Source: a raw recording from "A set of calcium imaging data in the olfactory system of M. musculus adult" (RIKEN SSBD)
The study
In vivo two-photon GCaMP imaging of the adult mouse olfactory system (sensory neuron cell bodies, their axon terminals in glomeruli, and mitral/tufted cells), comparing activity during nasal airflow and during odors at several dilutions.

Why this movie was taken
It is one of many odor trials, not chosen for what it shows. A living, tracheotomized mouse is given valeraldehyde 1:100 (inferred from the label) for 12 s, with artificial sniffing at one cycle per 0.6 s (inferred). GCaMP3 reports calcium in mitral/tufted cells, probably dendrites in glomeruli (inferred). Both panels show the same 461 x 24 µm strip, 0.66 µm per pixel. Top: fluorescence (gray), lightly smoothed. Bottom: dF/F against the 48-53 s mean, 4 µm blur; black no change, red +30%, yellow +80%, white +150% or more, blue -25%, cyan -50%. The 271 frames, 0.103 s apart, each average 3 scans and cover 48.0-75.9 s of an 81 s recording. Odor onset at about 55 s is only inferred, from signal timing in sampled trials of the series; no stimulus or breathing traces exist. Motion and bleaching are uncorrected, and the detector offset is not subtracted.

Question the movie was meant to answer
Does calcium in mitral/tufted cells change around the odor period, and if so where, when, and with what relation to the sniff cycle?

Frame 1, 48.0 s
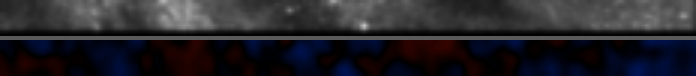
The mitral and tufted cells, output neurons of the olfactory bulb, are at rest before the inferred odor onset, with no clear calcium response anywhere along the strip. Each normally sends one primary dendrite into a single glomerulus, where its tuft receives glutamate from sensory axons that share one odorant receptor. Local interneurons, including periglomerular and short-axon cells, inhibit these tufts and the sensory terminals, so an odor can excite some glomeruli while suppressing others.

GCaMP3 fluorescence here forms broad brighter territories separated by dimmer gaps, with a few bright puncta. The territories are probably dendritic tufts of neighbouring glomeruli and the puncta dendrites seen in cross-section, though so narrow a strip cannot confirm either. Resting brightness reflects indicator level and dendrite density as well as calcium, so the brighter territories need not be more active.

Against the 48-53 s mean, small patches lie slightly above or below baseline without following the territories, as expected from noise plus perhaps weak spontaneous or airflow-driven activity. In other work, airflow alone can entrain these cells through mechanosensitive sensory neurons; one frame cannot show a 0.6 s rhythm. Valeraldehyde, an aliphatic aldehyde, will test which tufts are excited or inhibited, and whether they follow the sniffs.

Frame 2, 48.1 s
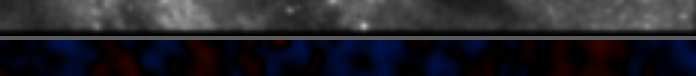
The mitral and tufted cells remain at rest, with no calcium response that persists from one frame to the next. The small departures from baseline have rearranged within 0.1 s: the tissue just beyond the brightest punctum, slightly above its mean a moment ago, is now slightly below it, while a weak rise appears in the territory farther along the strip. The resting fluorescence pattern of probable tufts and puncta is otherwise unchanged.

This speed helps identify the flicker. In other neurons, GCaMP3 takes several hundred milliseconds to dim after calcium falls, so a real calcium signal in a tuft should largely carry over between frames. Patches that reverse sign this quickly are therefore probably mostly photon noise, perhaps with slight tissue movement. A weak airflow-driven rhythm could still lie beneath it, but two frames span only about a sixth of one 0.6 s sniff cycle.

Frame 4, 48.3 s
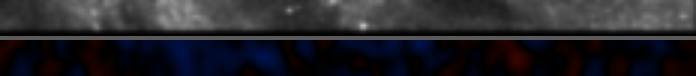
The mitral and tufted cells are still at rest, and no probable tuft has begun a sustained calcium rise or fall. In the brightest territory, a small rise above the pre-odor mean gives way to a weak, broader dip within 0.2 s. In the long territory at the far end of the strip, a faint rise carries over for one frame and then breaks into smaller patches, while a new spot appears near that territory's edge.

That brief carry-over leaves room for a little real calcium fluctuation, such as spontaneous glutamate input or airflow drive, but it is no larger than the surrounding flicker, so noise remains the simpler reading. The recording has now covered about half of one inferred sniff cycle. If airflow strongly drove these glomeruli, whole tufts should probably rise or fall together; instead, most patches split the territories, which argues against a strong shared swing so far but cannot exclude a weak one.

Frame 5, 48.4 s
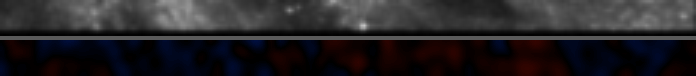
The mitral and tufted cells stay at rest, and no probable tuft switches into a lasting response. The dip in the dim tissue beyond the brightest territory largely fades within 0.1 s. Weak rises now extend, in broken patches, from the territory holding the brightest punctum across the dim gap to the start of the long far-end territory, while part of that far territory dips.

These rises are more contiguous than earlier ones, but they run through both probable tuft and gap and stay close to the flicker in size. A glomerulus receiving shared glutamate input should probably brighten as a unit and stop near its own border. Noise therefore remains the simplest reading, perhaps with slight tissue movement from heartbeat or breathing, which can shift fluorescence across several territories at once. Weak airflow-driven calcium in several neighbouring tufts is possible, but would need to recur at 0.6 s intervals, and not even one full inferred cycle has passed.

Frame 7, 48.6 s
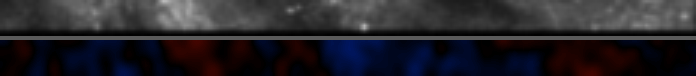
The mitral and tufted cells remain at rest, with no lasting calcium response. The weak rise across the brightest punctum's territory and the dim tissue beyond it is lost within 0.1 s, and by 0.2 s that territory averages about 5% below its mean. Single patches this faint can be noise, but a swing averaged over a whole territory is harder to blame on photons alone. A fall of a few percent in 0.2 s is also not too fast for GCaMP3, which loses signal over roughly 0.2 s in beating heart cells (PMC4630588). Slight movement and weak airflow-driven calcium are therefore both open. The far-end territory likewise dips, then partly rises above baseline one frame later.

The brightest territory moves the other way: a faint rise of about 3% covers much of it and carries over for two frames. Weak shared glutamate input to one tuft could do this, but it remains close to the flicker in size, so it is not yet an event.

About one inferred sniff cycle has now passed. Tissue just beyond the punctum, slightly above its mean at 48.0 s, is now below it, giving no sign yet of a 0.6 s repeat there. One noisy cycle cannot exclude weak airflow drive.

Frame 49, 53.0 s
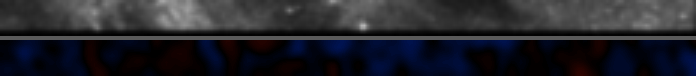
The mitral and tufted cells show no sustained calcium response through about seven inferred sniff cycles, but a weak rhythm has emerged at the inferred sniff rate. The territory holding the brightest punctum rises and falls about every 0.6 s, typically from 3-5% below its mean to a few percent above it, with its largest crest near +9% at 51.4 s. The dim tissue beyond it and the near end swing broadly in step. The most recent crest, near 52.5 s, gives way to slightly low signal by 52.8-53.0 s. The brightest territory moves only weakly and out of step, and the far end hardly takes part.

This rhythm reverses the earlier preference for noise in that territory. Nasal airflow may be driving these tufts lightly before any odor arrives: in other work, olfactory bulb output neurons lock to the sniff without odor, and mechanosensitive sensory neurons are thought to contribute (PMC7378796). The swing fills much of a probable tuft and has no matching sideways tissue movement. However, it also appears at some gap edges, so slight axial movement linked to airflow cannot be excluded. The effect is only a few percent, and without a breathing trace its cause and sniff phase remain unproven.

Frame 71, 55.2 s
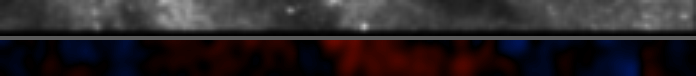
The mitral and tufted cells may be starting to respond in the territory holding the brightest punctum, close to the inferred odor onset. Until 55.1 s that territory keeps its weak pre-odor swing: low near 54.7 s, slightly raised at 55.0 s and back at baseline at 55.1 s. At 55.2 s it brightens to about +7%, together with the dim tissue beyond it, at a moment when the earlier 0.6 s swing should be falling toward a trough. The rise therefore looks new. Much of the far-end territory stays slightly low, so the whole strip is not simply brightening.

If the rise is real, glutamate from odor-activated sensory axons is probably depolarizing the tufts and letting calcium in. Its spread past the apparent tuft edge could mean a neighbouring or out-of-focus glomerulus is involved. It lasts only one frame so far, however. The tissue shifts by up to about 0.7 µm near 55.0 s but is back in place by 55.2 s, which makes sideways movement a weaker explanation. An earlier weak rise near the near end has already faded.

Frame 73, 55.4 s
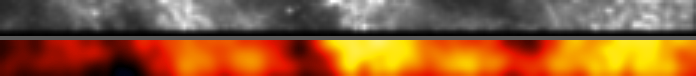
The mitral and tufted cells now respond strongly, close to the inferred odor onset. The territory holding the brightest punctum leads, extending its weak rise at 55.2 s to roughly +45-50% in 0.1 s and about +75-80% by 55.4 s, with the dim tissue beyond it close behind. The far-end territory, slightly low before, lags by only about half a frame and then jumps to nearly the same level. The brightest territory reaches only about +45-50%. This confirms the tentative onset: dendritic structures brighten almost in place, and the gap before the leading territory changes little, so movement is an unlikely cause.

Glutamate from sensory axons is probably depolarizing many tufts, with calcium entering through NMDA receptors and voltage-gated channels, helped by spikes. In other work, glutamate input starts at different times in different glomeruli, over roughly 0.1 s (PMC8059884), which could explain the small stagger. At this high concentration, broad recruitment is plausible, though out-of-focus dendrites may blur borders. No territory is suppressed, and one rise cannot show that the odor response follows the sniffs.

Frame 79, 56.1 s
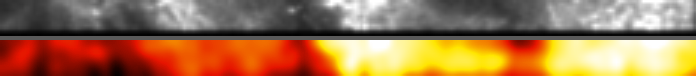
The mitral and tufted cells now show a second calcium rise, the first hint that their odor response follows the sniffs. In the leading territory, which holds the brightest punctum, GCaMP3 climbs to about +90% by 55.5-55.6 s, levels off, then steps up from 55.9 s to about +115% at 56.1 s; the dim tissue beyond follows a similar course. The far-end territory peaks near +113% at 55.6 s, sags, and rises again to about +120% by 56.1 s. The two rises begin roughly 0.6 s apart, matching the inferred cycle, so each sniff probably delivers a fresh volley of glutamate before the slow indicator has dimmed, and the signals summate.

The brightest territory was late rather than weak: it reaches about +75%, in places above +80%, at 55.5-55.6 s, then falls to about +40% by 56.1 s. Briefer or weaker input, or stronger local inhibition, could explain that fall. Two rises suggest sniff locking but do not establish it.

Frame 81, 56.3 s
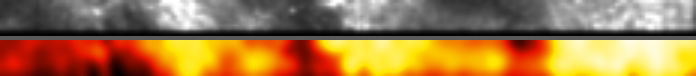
The mitral and tufted cells of the brightest territory now produce their own second calcium rise, strengthening the case for sniff locking. GCaMP3 there climbs from about +40% to nearly +80% in 0.2 s, joined by a smaller patch just beyond it, while the leading territory and the dim tissue past it ease down. The far-end territory peaks at 56.2 s, then dims slightly. The gap before the leading territory barely changes as the brightest one rises, which argues against a shared brightness change. The tissue slips about 1.5 µm toward the far end from 56.0 s, too little to lift a whole territory.

The tufts now crest in a clear order: leading territory near 56.1 s, far end one frame later, brightest territory about 0.2 s after the first. The first volley was less ordered: the leading territory started slightly early, but the far end and brightest territory rose almost together, and the brightest crested no later than the others. Each tuft probably has its own delay within the sniff, set by how its receptor is driven and by local inhibition. The fall at 56.1 s was therefore probably a trough between sniffs, not a response ending. The brightest territory's deeper trough suggests briefer calcium entry per sniff. Two cycles still cannot prove locking without a breathing trace.

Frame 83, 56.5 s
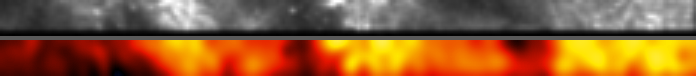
The mitral and tufted cells now lose calcium signal in all the responding territories at once, probably as they enter the trough after the second sniff volley. The far-end territory falls furthest, from nearly +115% to about +70% in 0.2 s. The leading territory and the dim tissue beyond it also decline, and the brightest territory, which peaked last, has already turned down to about +55%. All three remain well above baseline. The puncta stay in place over this interval and the gap before the leading territory changes little, so movement or a strip-wide brightness loss is an unlikely cause.

Between volleys, glutamate input probably wanes, local inhibition curbs firing, and calcium is pumped out. The far-end decline is compatible with GCaMP3's slow release of calcium. The near-end tissue drops from roughly +20-25% to about +13%, so its weaker signal follows the same trough. If locking holds, the leading territory should rise again near 56.6-56.7 s.

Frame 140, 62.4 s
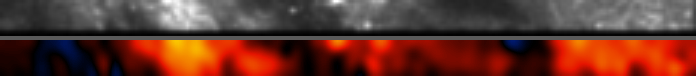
The mitral and tufted cells settle from their strong first response into weaker volleys that recur about every 0.6 s, interrupted by one outsized volley. From about 57 s the rise and fall repeat cycle after cycle, which greatly strengthens the case for sniff locking. By 62 s the leading territory peaks near +37%, a third of its early maximum, with troughs near +12-15%; the dim tissue beyond it nearly returns to baseline between rises. The brightest territory usually peaks near +35-40%, about half its early level. Sensory neurons have probably adapted, since in other work the loss of glomerular response during prolonged odor is mainly peripheral (PMC4585128); local and presynaptic inhibition may add to it.

At 60.8-61.2 s the far end surges to about +95% and the brightest territory to about +75%, with the patch beside it, while the leading territory gives a slightly weaker volley than usual. This selectivity argues against a common brightness change or a uniformly stronger sniff; selective input or brief release from inhibition is possible. The next cycles shrink again: near 62.2-62.4 s the far end reaches about +55% and the brightest territory about +50%.

Within each ordinary cycle the far end follows the leading territory almost at once, and the brightest territory crests about 0.2 s later. Near-end patches dip only about 2% below baseline, too little to establish inhibition.

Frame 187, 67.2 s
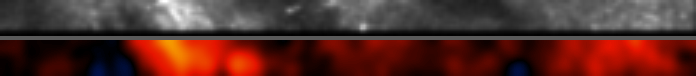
The mitral and tufted cells still follow the rhythm about 12 s after the inferred onset, near the expected end of the odor, and their adaptation has nearly levelled off. The leading territory climbs from about +10% to +30% at 66.9 s, then returns to about +11% by 67.2 s; its peaks have slipped only slightly from about +37% near 62 s. The far end still peaks near +40-45%, with its latest crest at 66.9-67.0 s. Sensory input and inhibition have probably come close to a balance.

The brightest territory has drifted later in the cycle. Its delay behind the leading territory grows from about 0.2 s to nearly 0.3 s, so the two now run almost opposite: it is high at 66.7 s (about +50%) and 67.2 s, and low, near +30%, around 66.9 s. Its troughs, about +15-25% near 62-63 s, are now near +30%, suggesting more sustained calcium, perhaps from prolonged input or slower clearance. Opposed phases make a shared movement or brightness artefact unlikely as the rhythm's source.

The tissue slides back about 2 µm near 64.7-65.0 s, close to its pre-odor position, so small dips along territory borders are weak evidence for lateral inhibition. The 67.2 s low matches a normal trough; a missing rise near 67.4-67.5 s would suggest the odor has ended.

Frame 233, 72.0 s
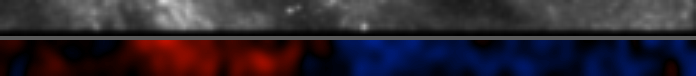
The mitral and tufted cells part ways once the odor drive stops: most tufts fall silent, while the brightest territory rebounds strongly. The leading and far-end territories give no volley after 66.9 s. The far end drops from about +40% to +6% by 67.5 s, and the leading territory falls slightly below its pre-odor mean by 67.7 s and stays there. The brightest territory instead climbs from 67.5 s to nearly +80% at 67.9 s and about +85% at 68.5 s, above its early response peak. The patch beyond it reaches almost +50%, and thin strands on its near side brighten too. Crests return about every 0.6 s, then shrink to about +25% at 71.6 s, with the signal near +15% at 72.0 s.

Calcium therefore probably enters anew with each sniff, rather than merely being cleared slowly. As the odor thins, receptors may leave saturation or sensory terminals recover from depolarization block, or neighbouring tufts may stop inhibiting this one; lingering odor or airflow could then drive each crest. In other work, some bulb neurons respond at odor offset (PMC3578271) and some glomeruli keep receiving glutamate after it (PMC8059884). The rise starts before a sideways slip of about 1.5 µm near 68.2 s and the neighbours do not share it, so movement is not a good explanation.

The leading territory now sits about 5-9% low and the far end about 2-5%. Residual inhibition is possible, but the dip also crosses a gap, so bleaching or drift may contribute.

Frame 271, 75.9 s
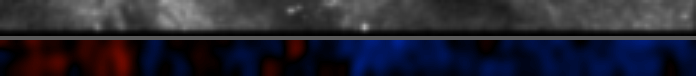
The mitral and tufted cells of the brightest territory end their post-odor activity gradually, still in step with the inferred sniff interval. GCaMP3 there crests near +23-25% at 72.2 and 72.7 s, then only about +8-10% between 73.3 and 74.5 s, and reaches baseline by about 75.0 s, where it stays for more than one inferred cycle. The patch just beyond it follows. Shrinking sniff-spaced crests suit a drive that fades with each cycle, such as lingering odor being cleared, better than one smooth slow depolarization or calcium extrusion alone.

The leading territory remains about 5-10% below the pre-odor mean and the far end about 3-6%, with no recovery since 72.0 s. Lasting inhibition is possible, but bleaching or focus drift looks at least as likely, because the dip still crosses tuft and gap. A ripple of a couple of percent continues in the leading territory at about 0.6 s, like its weak pre-odor swing, so light airflow drive or slight airflow-linked movement probably persists.

Between the near end and the brightest territory, a thin oblique strand, probably a dendrite, swings from about +25% at 75.3 s to +6% and partly back within roughly 0.5 s. The tissue slips and returns by about half a micrometre at the same time, so movement probably explains much of it, though sniff-driven calcium cannot be excluded.

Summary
Mitral and tufted cells receive glutamate from odor-activated sensory axons in glomeruli, under inhibition from local interneurons. Before odor, GCaMP3 in their probable tufts showed only a weak swing of a few percent, clearest in the territory holding the brightest punctum. At 55.2-55.4 s that leading territory rose first, with the far end and brightest territory close behind. The first two passed +100% by about 56 s. A second rise peaked in the order leading, far end, brightest.

Signals then declined unevenly to rhythmic volleys, probably through receptor adaptation and inhibition. By 62 s the leading territory peaked at about a third of its early maximum, the brightest usually at about half. At 60.8-61.2 s the far end and brightest territory surged while the leading one did not. Leading and far-end volleys stopped after 66.9 s, which supports odor ending near 67 s. The brightest territory then rebounded to about +85% at 68.5 s and faded in sniff-spaced crests, reaching baseline by about 75 s.

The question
Yes for where and when; the sniff relation is strongly supported but not proven. Calcium rises from 55.2-55.4 s across most of the strip, strongest in the leading and far-end territories. It falls near 67 s everywhere except the brightest territory and tissue beside it, which stay raised for several more seconds.

All responding territories cycle about every 0.60 s during the odor. The far end follows the leading territory by about 0.04 s and the brightest by about 0.2 s, growing to nearly 0.3 s by 67 s. A swing of about 3% either side of the mean, at the same interval, exists before odor in the leading territory and recurs in three other trials; weak airflow drive or axial tissue movement could cause it. Without a breathing trace, true sniff phase is unknown. Sustained suppression is not established: the late dip of about 5-10% could be bleaching or drift.

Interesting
1. The brightest territory responds at odor offset at least as strongly as at onset. Recovery of saturated or blocked sensory input, release from lateral inhibition, or lingering odor carried by each sniff could cause this. I am confident of the event: the territory also outlasts its neighbours in three other trials, though the level there just after odor ranges from about +28% to +85%. Imaging sensory terminals and tufts together, across dilutions and with inhibition blocked, would separate these causes.

2. The far-end and brightest tufts surge together at 60.8-61.2 s, reaching about +95% and +75%, but the leading territory does not. Selective input or brief release from inhibition is possible; movement or a common brightness change fits poorly. Of three other trials, one shows several large far-end volleys at various times and two do not, so the surge is not fixed to the odor clock. Airflow and odor-concentration recordings would test it.

3. The brightest territory lags the leading one and drifts to nearly opposite phase by 67 s. Different receptor affinities, odor clearance or local inhibition could set each delay. I am confident of the stagger, less so that each territory is one glomerulus. Wider, faster imaging would test this.

